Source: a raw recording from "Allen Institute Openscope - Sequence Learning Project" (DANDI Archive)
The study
Head-fixed mice passively watch three 2 s greyscale natural movie clips (A, B, C) while a multi-plane two-photon microscope images four visual cortical areas at two depths each. Sessions in random order come before and after training in the fixed order A-B-C. The collection was made to test whether cortical neurons come to predict a learned sequence, and whether this is common to several areas.

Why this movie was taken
It is one excerpt of many, not chosen for its content. Awake female mouse 703102 (141 days, Cux2-CreERT2;Camk2a-tTA;Ai93(TITL-GCaMP6f)) is 41 min into a training session, repeats 413-423 of 500, with two earlier training sessions on record. Primary visual cortex (V1), 265 µm deep. GCaMP6f in upper-layer excitatory neurons brightens when a cell fires. Left: fluorescence, fixed contrast. Right: dF/F against each pixel's median in this clip, 0% (black) to +51% (white); flickering speckle is noise. 142 frames over 59.32 s, about 0.42 s apart, each averaging 4 raw frames; motion-corrected, cropped, shrunk and smoothed; 1.19 µm per pixel. Clips run back to back: A starts at -1.2 s, B at 0.8 s, C at 2.8 s, then every 2 s in that order. Recorded running speed is 0 cm/s throughout. Steady activity is hidden in the right panel; brief events are blurred by averaging.

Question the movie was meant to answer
Which V1 cells brighten, when, and does their activity bear any consistent relation to the clips in the repeated sequence?

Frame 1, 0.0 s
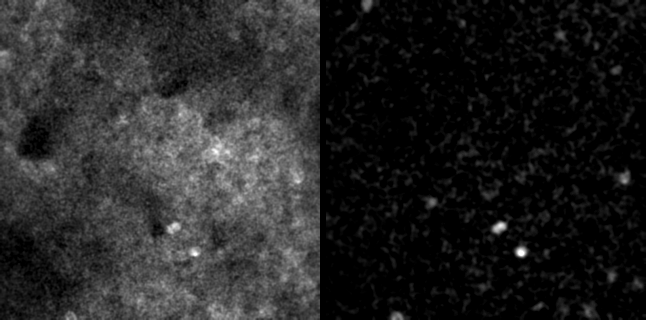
This is a sheet of layer 2/3 in primary visual cortex, where Cux2-lineage pyramidal neurons express GCaMP6f. When such a neuron spikes, calcium enters through voltage-gated channels and the indicator brightens within tens to hundreds of milliseconds, then fades over a further few hundred, so each bright soma reports recent firing rather than single spikes. The grainy glow between somata is neuropil, the mesh of labelled dendrites and axons; the dark gaps are probably blood vessels, which carry no indicator and shadow tissue beneath them. Thalamic input, recurrent excitation, local inhibition and feedback together decide which cells fire, and in mouse V1 such firing is typically sparse. The experiment asks whether individual cells fire at a fixed point in the A-B-C cycle, which repeats every 6 s, and whether training adds prediction.

Now, 1.2 s into clip A with the mouse stationary, the population is mostly quiet. Two neighbouring soma-sized sources, one beside a dark gap, stand well above their medians, and a few others, including cells near the edges of the field, are weakly raised. The pair may be driven by a feature in A, but spontaneous firing would look the same; only recurrence at later A presentations can separate them.

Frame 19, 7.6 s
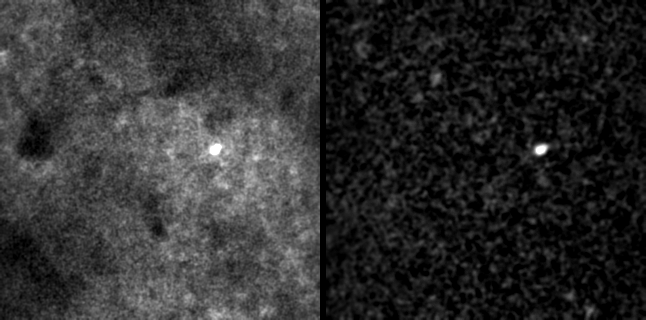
Different small groups of neurons fire as the clips change, and few of them stay active for long, which fits sparse, feature-selective coding. The initial pair has separated. Its vessel-adjacent member stays weakly raised through B, climbs to the display ceiling 1.4 s into C and is gone by late A, so it is not tied to A alone. Its partner drops out through B and C, then fires to the ceiling 1.1 s into the second A, almost the moment (1.2 s) at which it was bright in the first. Two cells near the lower-right edge of the field, raised around the end of the first A, also brighten again 1.5 s into the second. These are the first hints of clip-locked firing, though one recurrence could be chance.

The strongest cell, near the centre, brightens 0.2 s into A, loses about half its signal, then fires again 0.8 s into B. Two separate bursts are likelier than slow indicator decay. It was quiet 0.5 s into the previous B, so its drive may be spontaneous or variable, or confined to a brief part of B. A neighbouring source about 11 µm away, not this cell, was active in C, as was another lower-right-edge cell that reached the ceiling 0.6 s into it.

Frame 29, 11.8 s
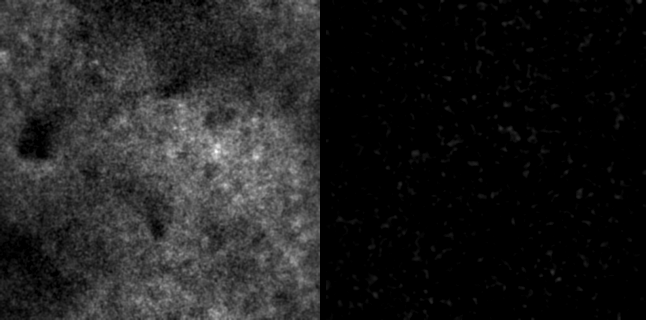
Activity passes to a new set of cells in late B. Several scattered neurons are raised together 1.6 s into that clip, and most have faded by C onset, which suggests a brief shared drive. The central cell weakens through this B and stays moderately raised into C, so it is not confined to one clip. A cell about 50 µm beside it, toward the edge of the field, surges at the B-to-C boundary, peaks within 0.5 s of C onset and has largely faded by 1.3 s. The surge could reflect late B, a very early C response or anticipation, and each sample averages too long to separate these.

The central cell's immediate neighbour fires through C, reaching the ceiling 1.3 s in. It is not the source seen in the earlier C, whose soma lies about 12 µm away, so no cell has yet repeated in C.

As A begins, two adjacent cells near the centre fire together 0.6 s in. By 1.0 s almost every cell is quiet, including the initial pair, which weakens the case that A drives them. The whole field dims too, as it did about 1.5 s into both earlier As. The field's fine structure does not change with its brightness, so a fall in neuropil activity is likelier than a focal shift.

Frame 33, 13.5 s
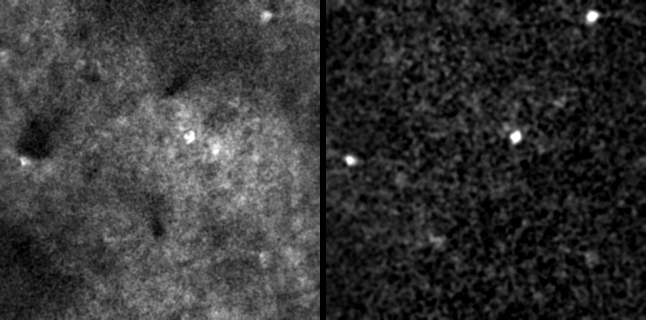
After staying almost silent through late A and the first 0.2 s of B, V1 fires abruptly in three widely separated neurons. All are at baseline at 13.0 s and strongly bright one sample later, 0.7 s into B. One lies near the centre, one against the large dark gap and one near the upper-right edge. The central cell's bright ring around a darker middle fits a soma with GCaMP6f excluded from its nucleus. Simultaneous firing so far apart suggests shared drive, perhaps from a moment in B, rather than local spread.

This is not the central cell of the previous B, which lies about 30 µm away and stays near baseline. It is one of the two that fired together 0.6 s into the A just past, so it is not confined to B either.

The lower-right pair does not brighten late in this A, which weakens its apparent clip locking. The field-wide signal, at its lowest late in A, climbs with the volley, as it did in the middle of both earlier Bs. The gaps do not change size with it, so the neuropil is probably receiving more synaptic input at that moment.

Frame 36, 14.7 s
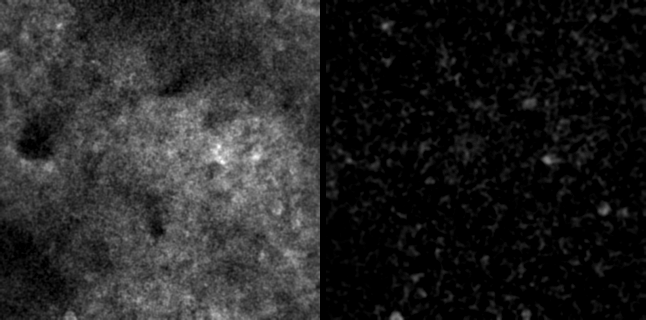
The shared mid-B burst ends within about a second, and the cells drop out at different rates. By 1.1 s into B the central cell has lost at least half its signal and it is near baseline by 1.5 s, which fits a brief volley followed by fast GCaMP6f decay. The upper-right cell is fading, while the vessel-adjacent cell stays bright one sample longer, probably through extra spikes or a larger starting signal.

As they fade, the volley widens: two cells near the upper-left edge fire together at 1.1 s, with about eight weaker ones scattered over the field. One of the upper-left pair is almost gone by 1.5 s, the other by 1.9 s. Such a relay would follow if successive moments of B drive different cells, but spontaneous firing could produce it too.

Just before C, only a few weak sources remain, toward the right side and bottom edge. Of the scattered late-B cells of the previous cycle, only one, toward the right edge, clearly returns, weakly, at 1.5 s, and no strong surge precedes C, so late-B drive gains little support and anticipation none. The background falls back at the last sample, which could hide weak responses.

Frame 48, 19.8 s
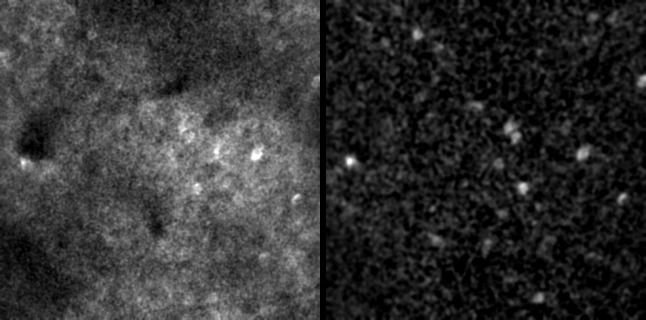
V1 again recruits scattered neurons together about 1.0 s into B, giving the best evidence so far for a clip-locked response. Almost all were at or near baseline 0.1 s into B. The three somata that led the previous mid-B burst fire again: the upper-right one first, at 0.6 s, then the ones against the large dark gap and near the centre. Several of the weaker cells of that burst return as well, with additional right-hand neurons. Repeated membership, not just repeated timing, suggests that a shared moment in B drives them. The whole field is also raised, as in the middle of every B so far, probably from neuropil activity, so the faintest sources are unreliable.

Before this, activity was sparse. A central-right neuron fires very strongly 0.8 s into C and is nearly silent by 1.6 s; it is the same soma that fired 1.3 s into the previous C, so a C link gains support. A lower-left cell stays raised from late C into early A, and one of the lower-right-edge cells brightens 1.3 s into A. It also fired late in the first two As, so it has now done so in three of four. Recurrence suits sensory drive but cannot by itself show learned prediction.

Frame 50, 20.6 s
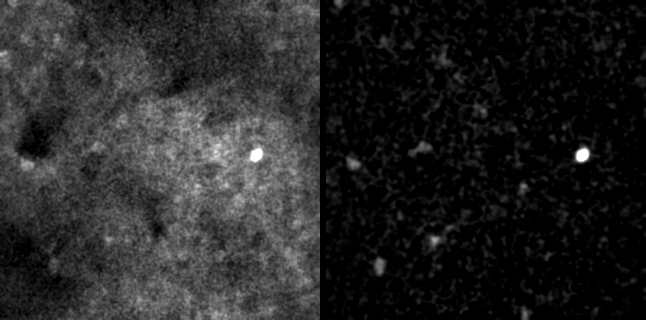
The mid-B volley breaks up within about 0.8 s while one right-hand neuron goes on to fire intensely. It is moderately raised 1.0 s into B, reaches the display ceiling by 1.4 s and stays there at 1.8 s, just before C. This probably reflects a sustained burst, although GCaMP6f decaying from a very high peak could also hold it at the ceiling. A faint streak beside it at 1.4 s may be a dendrite or a neighbouring cell.

The other recruits follow different courses. The central pair and the right-hand edge cell are quiet by 1.4 s, the cell below centre peaks then and is nearly gone by 1.8 s, and the vessel-adjacent cell fades. Two lower-left cells are still raised late in B.

The right-hand neuron is the same soma that surged at the B-to-C boundary two cycles ago, so a response near that boundary regains some support. Its rise now clearly precedes C, so C onset cannot have triggered it, but the previous cycle lacked this surge, and stimulus drive, anticipation and spontaneous bursting remain possible.

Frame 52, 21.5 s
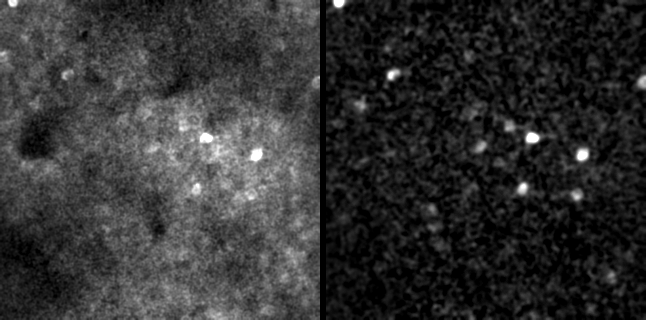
V1 hands activity to a largely new set of neurons as C begins, while the intensely firing right-hand cell continues across the boundary. It is only slightly smaller 0.7 s into C, after about 1.3 s near or at the display ceiling. GCaMP6f usually fades faster than that, so it probably kept spiking. It is the cell that surged two cycles ago, so activity spanning late B and early C has now appeared in two of three cycles.

The newcomers start at different times. A central cell and the right-edge cell rise within 0.2 s of C onset; the central one then fades while the edge cell persists. By 0.7 s, a central-right neuron has jumped from baseline to the ceiling. It is the same soma that fired 0.8 s into the previous C and 1.3 s into the one before, so it has now responded in three successive Cs, the strongest clip link of any single cell so far. Two upper-left cells also brighten, and the below-centre cell fires again after its B peak, so it is not B-specific. Staggered recruitment fits successive movie features, but does not demonstrate prediction.

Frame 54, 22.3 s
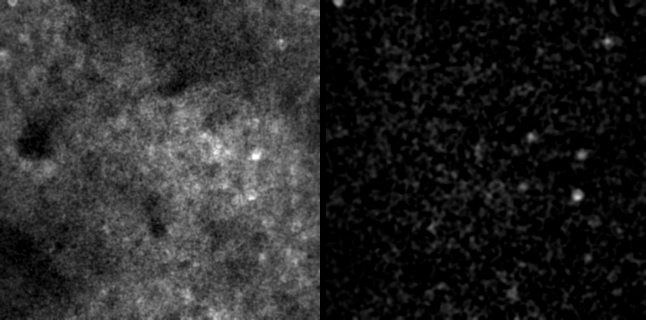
The early-C volley winds down without a comparable replacement, as most recruited neurons stop firing and GCaMP6f releases its calcium. The central-right neuron falls from the display ceiling to moderate by 1.1 s into C and is faint at 1.5 s, much like its strong response in the previous C, which ended by 1.6 s. The same soma thus shows a similar brief time course in two successive Cs, which suits a short-lived movie feature better than drive throughout the clip.

The right-hand neuron is still bright at 1.1 s but weak by 1.5 s, so its long burst probably ended around mid-C. The upper-left pair drops faster, and the below-centre cell fades nearly to baseline.

The neuron just below the right-hand cell instead dips slightly, then brightens at 1.5 s, probably through new spikes, while a cell near the upper-right edge becomes weakly active. Simultaneous dimming of the whole field may exaggerate the decline, but cannot explain these opposite changes.

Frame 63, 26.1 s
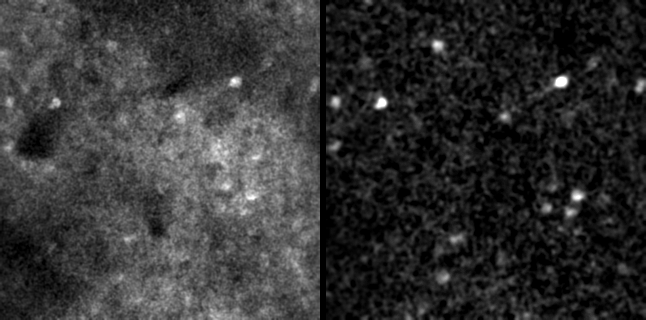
V1 stays active in a few cells just past A onset, falls nearly silent for the rest of A, then again recruits widely scattered neurons in mid-B. About seven cells are raised 0.3 s into A. The neuron below the right-hand cell, bright late in C, weakens by 0.8 s and is gone by late A. The lower-right-edge cell that fired late in three earlier As is raised from 0.3 s this time and lingers weakly, which blurs its late-A timing.

At 0.4 s into B two upper-left neurons are modestly raised. By 1.3 s about a dozen other sources are active, strongest beside the large dark gap and in the upper right. A volley with a quiet lead-in has now appeared in three successive Bs, which strengthens shared drive by the movie. Membership has changed, however: the trio that led the first two volleys stays quiet, and the active cell beside the gap lies on its opposite side. The neuron below the right-hand cell also fires again, so it is not C-specific.

A faint process from the upper-right soma is probably its calcium-filled dendrite. The background again reaches a low late in A and rises through mid-B, which makes neuropil input locked to the clip likelier than a chance focal shift; only the weakest sources are doubtful.

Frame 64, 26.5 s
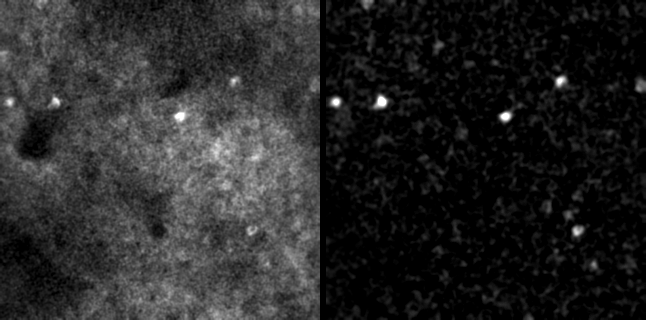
The mid-B volley breaks up as before, but 1.7 s into B a few V1 neurons keep firing or have newly joined. Most of the scattered recruits, including the right-hand cluster and the cells below centre, have dropped to or near baseline within one sample, as brief spiking stops and calcium clears. The cell beside the large dark gap stays bright and its neighbour at the left edge strengthens, while the upper-right cell is fading.

Against this decline, a cell near the centre climbs from weakly raised to very bright, and a lower-right neuron rises from baseline as a ring around a dark nucleus. Field-wide dimming may exaggerate the losses, but cannot produce these gains, which probably reflect new spikes. The central rise had begun by 1.3 s, so C onset did not trigger it; late-B drive, anticipation or spontaneous firing could. No intense right-hand burst like that of the previous late B is visible here, so that response looks variable.

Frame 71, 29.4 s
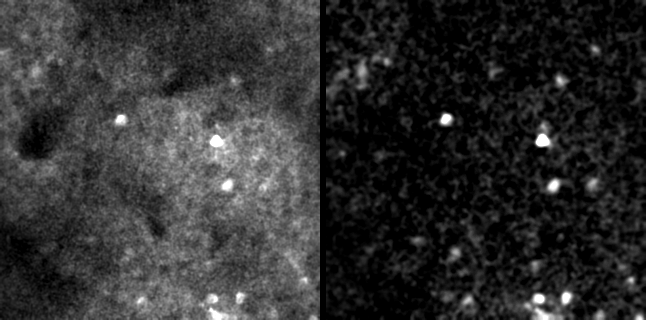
V1 turns over most of its active cells at the B-to-C boundary, then recruits new ones through late C and into A. The cell beside the large dark gap, its left-edge neighbour and the lower-right ring cell are near baseline 0.1 s into C, and the late-B central cell has fallen sharply, so their spiking probably stopped with B. About four other cells replace them at that sample, including ones below and just above centre.

A central-right neuron jumps to the display ceiling 1.0-1.4 s into C and is well down by 1.8 s. It is not the cell that fired in three earlier Cs: its soma lies about 12 µm away, and that cell is silent in this C, so the earlier C link is interrupted. The new cell fires again 0.2 s into A and stays at the ceiling at 0.6 s, so its drive is not exclusive to C. The neuron below it likewise fires in early C, fades, then returns at 0.6 s.

A cell left of centre starts with A, whereas a group along the lower edge is already active late in C. This A is livelier than earlier ones, with up to nineteen sources active, so the quiet A is not fixed; a raised field makes only the faint sources doubtful.

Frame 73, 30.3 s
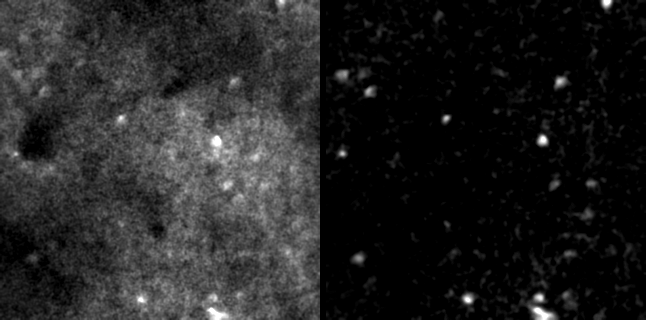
V1 stays active through the second half of A, but its membership keeps changing, so this is a staggered series of brief responses rather than one A volley. The central-right neuron remains at the display ceiling 1.1 s into A and is only slightly smaller at 1.5 s. That outlasts usual GCaMP6f decay, so it is probably still spiking, unlike its shorter burst in the C just past. The left-of-centre cell and the neuron below the central-right one fade, while the right-hand neighbour and a lower-central cell peak at 1.1 s and then decline.

By 1.5 s, new spikes probably drive cells at the top edge, beside the large dark gap and at lower left, with renewed firing near the bottom edge. These gains oppose the field-wide dimming. They precede B, so B onset did not trigger them.

Earlier late-A periods were nearly silent, so this activity looks variable, perhaps reflecting internal state. The lower-right source lost by 1.1 s is a different cell from the one that fired late in earlier As. That one has not fired so far in this A, which weakens its late-A link.

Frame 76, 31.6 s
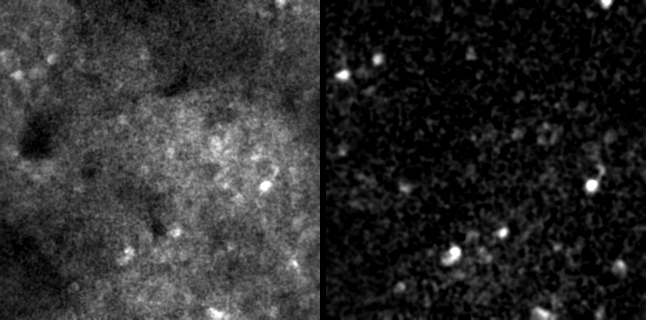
V1 carries activity across the A-to-B boundary in a few neurons, then recruits others about 0.8 s into B. The right-hand neuron is faint 1.5 s into A, clearly active just before B, and at the display ceiling 0.3 and 0.8 s into B. Its rise precedes B, so it reflects late A, anticipation or spontaneous bursting. It is not the right-hand cell of the earlier B-to-C bursts, which lies nearly 40 µm away and stays silent. The curved process beside it is probably a calcium-filled dendrite.

Two lower-right cells also fire at the end of A, but neither is the cell that fired late in earlier As. The stronger one, which was also active late in the last C, peaks 0.3 s into B, then fades, while the central-right neuron's long burst finally dies away.

By 0.8 s, two sources below centre jump up sharply, an upper-left cell strengthens beside one active since late A, and the top-edge cell fires again. This adds a fourth mid-B recruitment, but a smaller one without a quiet lead-in. The large-gap and upper-right sites stay quiet, so timing recurs better than membership. The raised background makes only faint sources doubtful.

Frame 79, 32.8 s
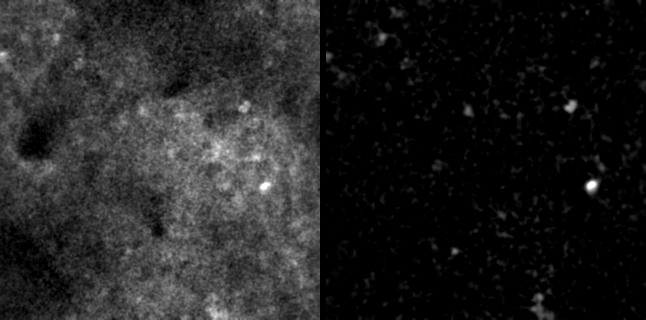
V1 lets its mid-B group fall away while the right-hand neuron keeps firing up to C onset. This cell stays at the display ceiling from early B, far longer than GCaMP6f decay usually allows, so it probably spikes repeatedly. The right-hand cell that burst at the B-to-C boundary in two earlier cycles is a different soma and stays silent, so this burst adds nothing to that link. Because the burst began in late A, it does not isolate a late-B or anticipatory response.

The other cells follow a staggered course. One below-centre source is almost gone by 1.2 s into B, while its partner declines over three samples. As the earlier upper-left pair fades, a left-edge cell lights up at 1.2 s, and another upper-left cell and one in the upper right follow by 1.6 s. These late gains are largely lost by C onset, suggesting brief firing. Earlier Bs also recruited upper-left cells late, though mostly different ones, giving weak support for a B link. The simultaneous field-wide dimming exaggerates the final losses.

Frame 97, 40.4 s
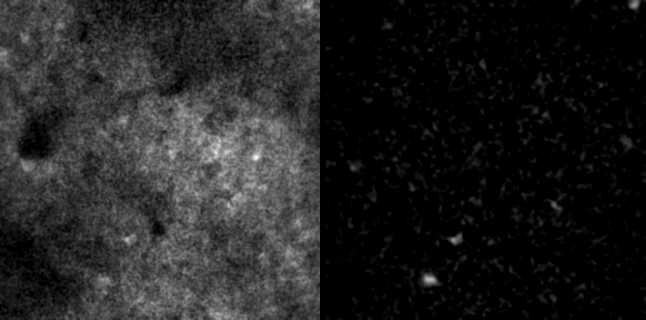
V1 passes through one more C-A-B-C stretch with few neurons active at a time, except for a late-B volley. The central-right neuron fires from 0.4 s into C, holds near the display ceiling to the end of the clip and is faint 0.5 s into A. It is the cell of the previous C, so it has now fired in two successive Cs, while its strong A burst does not repeat, which makes C the steadier link.

A neuron beside the large dark gap starts late in C, stays bright through A into early B and is weak by mid-B. GCaMP6f decay cannot account for that, so it probably keeps spiking across clips.

B recruits a top-edge neuron from 0.6 s. By 1.5 s cells below the gap, below centre, at the right and in the upper left have joined it, a smaller volley that comes later than before. The upper-left cell, which had fired from late A, was silent at 1.1 s, so this is a new burst; it lasts into C.

The right-hand cell of the earlier B-to-C bursts flickers at 1.5 s, then reaches the ceiling 0.7 s into C. It has now fired strongly near that boundary in three of six cycles. Late in C, a lower-left cell is newly active while the below-centre cell remains raised.

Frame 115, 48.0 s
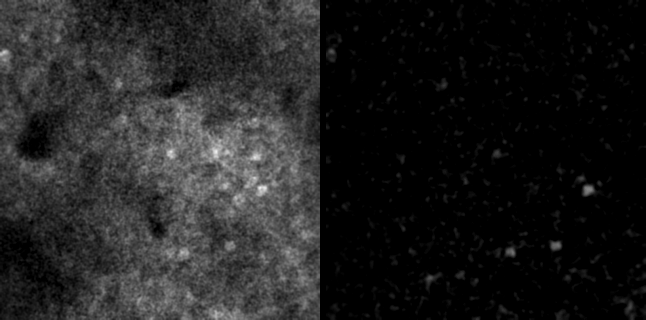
V1 again goes from near silence to a scattered volley in B, which supports shared drive by the movie. Several neurons fire 0.9 s into A, most strongly an upper-left cell at the display ceiling, but almost all are quiet 0.1 s into B. By 1.4 s, cells beside and below the large dark gap, at the top edge, below centre and near the lower-right edge have fired. The top-edge, below-gap and below-centre somata all fired in the previous B too, so membership repeats between these neighbouring cycles; a raised background makes only faint sources doubtful.

Most of this group is weak or gone 0.6 s into C, while a right-hand neuron climbs from weakly raised in late B to the ceiling. It is the B-to-C boundary cell, rising at almost the same phase as in the previous cycle. The small rise 1.4 s into B precedes C, but its peak follows C onset, so both clips may contribute. It is weak by late C.

The neuron below it then peaks 1.5 s into C and remains active 1.2 s into A, probably through repeated spikes. A central cell fires strongly 0.3 s into A, and two lower cells are active later in that clip.

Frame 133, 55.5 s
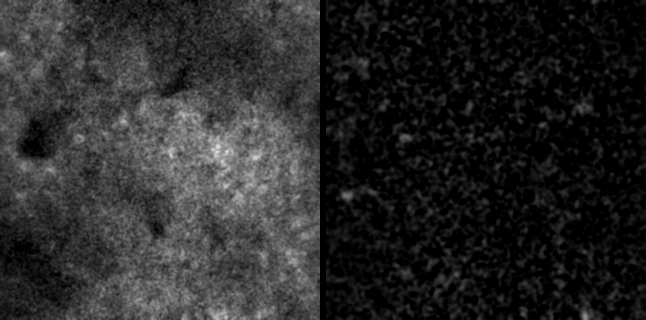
V1 stays sparse through this B-C-A-B stretch, but some cells recur in phase with the clips. In B the top-edge neuron peaks 0.8 s in, and the cell below the large dark gap follows at 1.7 s with a second top-edge neuron. Both the first top-edge cell and the below-gap cell have now fired in three successive Bs, though the volley is small.

The neuron below the right-hand cell starts weakly 0.9 s into C, reaches the display ceiling by 1.4 s, holds it to the end of the clip and fades over the first half of A. It peaked 1.5 s into the previous C, so its drive arises within C rather than at the C-to-A transition; the signal in A is continued firing or decay. The central-right cells and the boundary-active right-hand cell stay silent throughout this C, so their C links are intermittent.

A central neuron that fired strongly early in the previous A is moderately active 1.5 s into this one, so its timing is not fixed. The below-centre site also returns in A, and the gap-adjacent neuron fires strongly just before B, fading by 0.7 s into it. The left-edge source was also faintly raised early in the previous B, but the raised background makes this match tentative.

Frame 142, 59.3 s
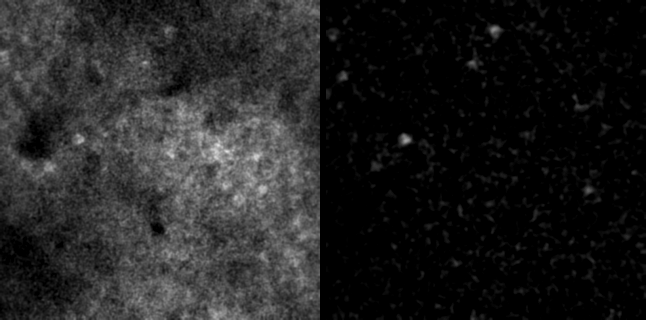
V1 ends the clip with another late-B volley that gives way to brief, staggered firing. From near quiet 0.7 s into B, scattered neurons are active by 1.2 s and about nine by 1.6 s, including cells around the large dark gap and a right-of-centre cell at the display ceiling. The cell below the gap has now fired 1.4-1.7 s into four successive Bs, the most regular B response of any single cell. The raised background cannot explain such strong sources. Almost all have faded at C onset, when a source just below the right-of-centre cell brightens strongly with a short tail, probably a calcium-filled dendrite. It is much weaker 0.4 s later.

The right-hand neuron that fired late in the last two Cs is bright again 1.3 s into this one, so it has peaked 1.3-1.8 s into three successive Cs; it was also weakly active in this B. The gap-adjacent neuron fires again in A, its main clip so far, along with top-edge cells.

Overall, the population and neuropil rise in mid-B recurs most regularly, while single cells join for a few cycles and drop out. That suits movie drive with slowly varying gain; learned prediction would need comparison across sessions.

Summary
In layer 2/3 of V1, thalamic, recurrent and feedback inputs converge on pyramidal neurons, while inhibition usually keeps firing sparse. Spiking admits calcium, which brightens GCaMP6f in the soma. Over 59 s, small scattered groups fired against a mostly quiet population, and most cells faded within about a second. Near silence gave way to a volley in B at 13.5, 19.8 and 26.1 s. Smaller or later B recruitment followed at about 31.6, 38.3, 44, 50 and 56.2 s. One central-right cell fired in three successive Cs (10.1, 15.6 and 21.5 s), and a neighbour about 12 µm away in the next two (27.8 and 33.7 s). A right-hand cell fired strongly around the B-to-C boundary near 9, 21, 39.5 and 45.4 s. Others resisted the rapid turnover: a different right-hand neuron stayed at the display ceiling from about 31.1 s to C onset at 32.8 s, probably by repeated spiking, and a gap-adjacent neuron fired from late C through A at about 34–37.5 s. Firing in A was variable, nearly absent in the second half of most repeats and lively at 28.8–30.7 s.

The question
The movie largely answers it for this minute. The most consistent relation is a population one: the field-wide signal falls to a low late in A and rises about 6% to a peak 0.5–1.5 s into B. Clip phase explains about half its variance, far more than when each cycle is shifted at random. Active cells go from about one in the first 0.5 s of B to about seven at 1.0–1.5 s. Single cells follow less faithfully. Of 129 active sites, 27 passed a test for clip phase at p<0.05, where randomly jittered data gave two to seven. Examples are the cell below the large gap, active 1.4–1.7 s into B in the last four complete repeats, and a right-hand cell peaking 1.3–1.8 s into the last three Cs. About ten cycles in fixed order cannot separate stimulus drive from prediction here. In the same mouse a week later, with clips in random order, the field-wide signal in area AM still depended on clip identity and was higher in B than in A, so clip content alone can probably produce it.

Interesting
First, volleys keep their timing but change partners gradually. The 13.5 and 19.8 s volleys share seven of thirteen sites, where chance predicts about 0.1, and the 38.3 and 44 s volleys share four, but widely separated ones share almost none. Slowly fluctuating gain, adaptation or arousal could gate a common movie drive. Across weeks, V1 responses to movies are also reported to keep their timing while their gain drifts (PMC8397750). The field's fine structure stayed constant, which argues against, but does not exclude, axial drift. Pupil tracking and traces across all 500 repeats could test this.

Second, one neuron's long burst spans B (32.8 s) while its neighbours fire briefly. This could mean recurrent drive, high intrinsic excitability or abnormal expression-related activity. In this genotype one of seven mice showed epileptiform events (PMC5604087), but those are brief and involve many cells at once, unlike this single-cell burst. Sustained firing is likely, its cause unknown. Unaveraged traces, then targeted patch recording, would help.

Third, the field-wide signal is locked to the clips. It scales everything in proportion, about 7–8% between the brightest and dimmest frames, without consistent change in the gaps, so neither focal shift nor stray screen light fits well. Neuropil is known to follow visual stimuli more reliably than single somata (PMC5519560), so synchronous input to dendrites and axons is my preferred cause; changing absorption by blood is the main alternative. A calcium-insensitive fluorophore would separate them.

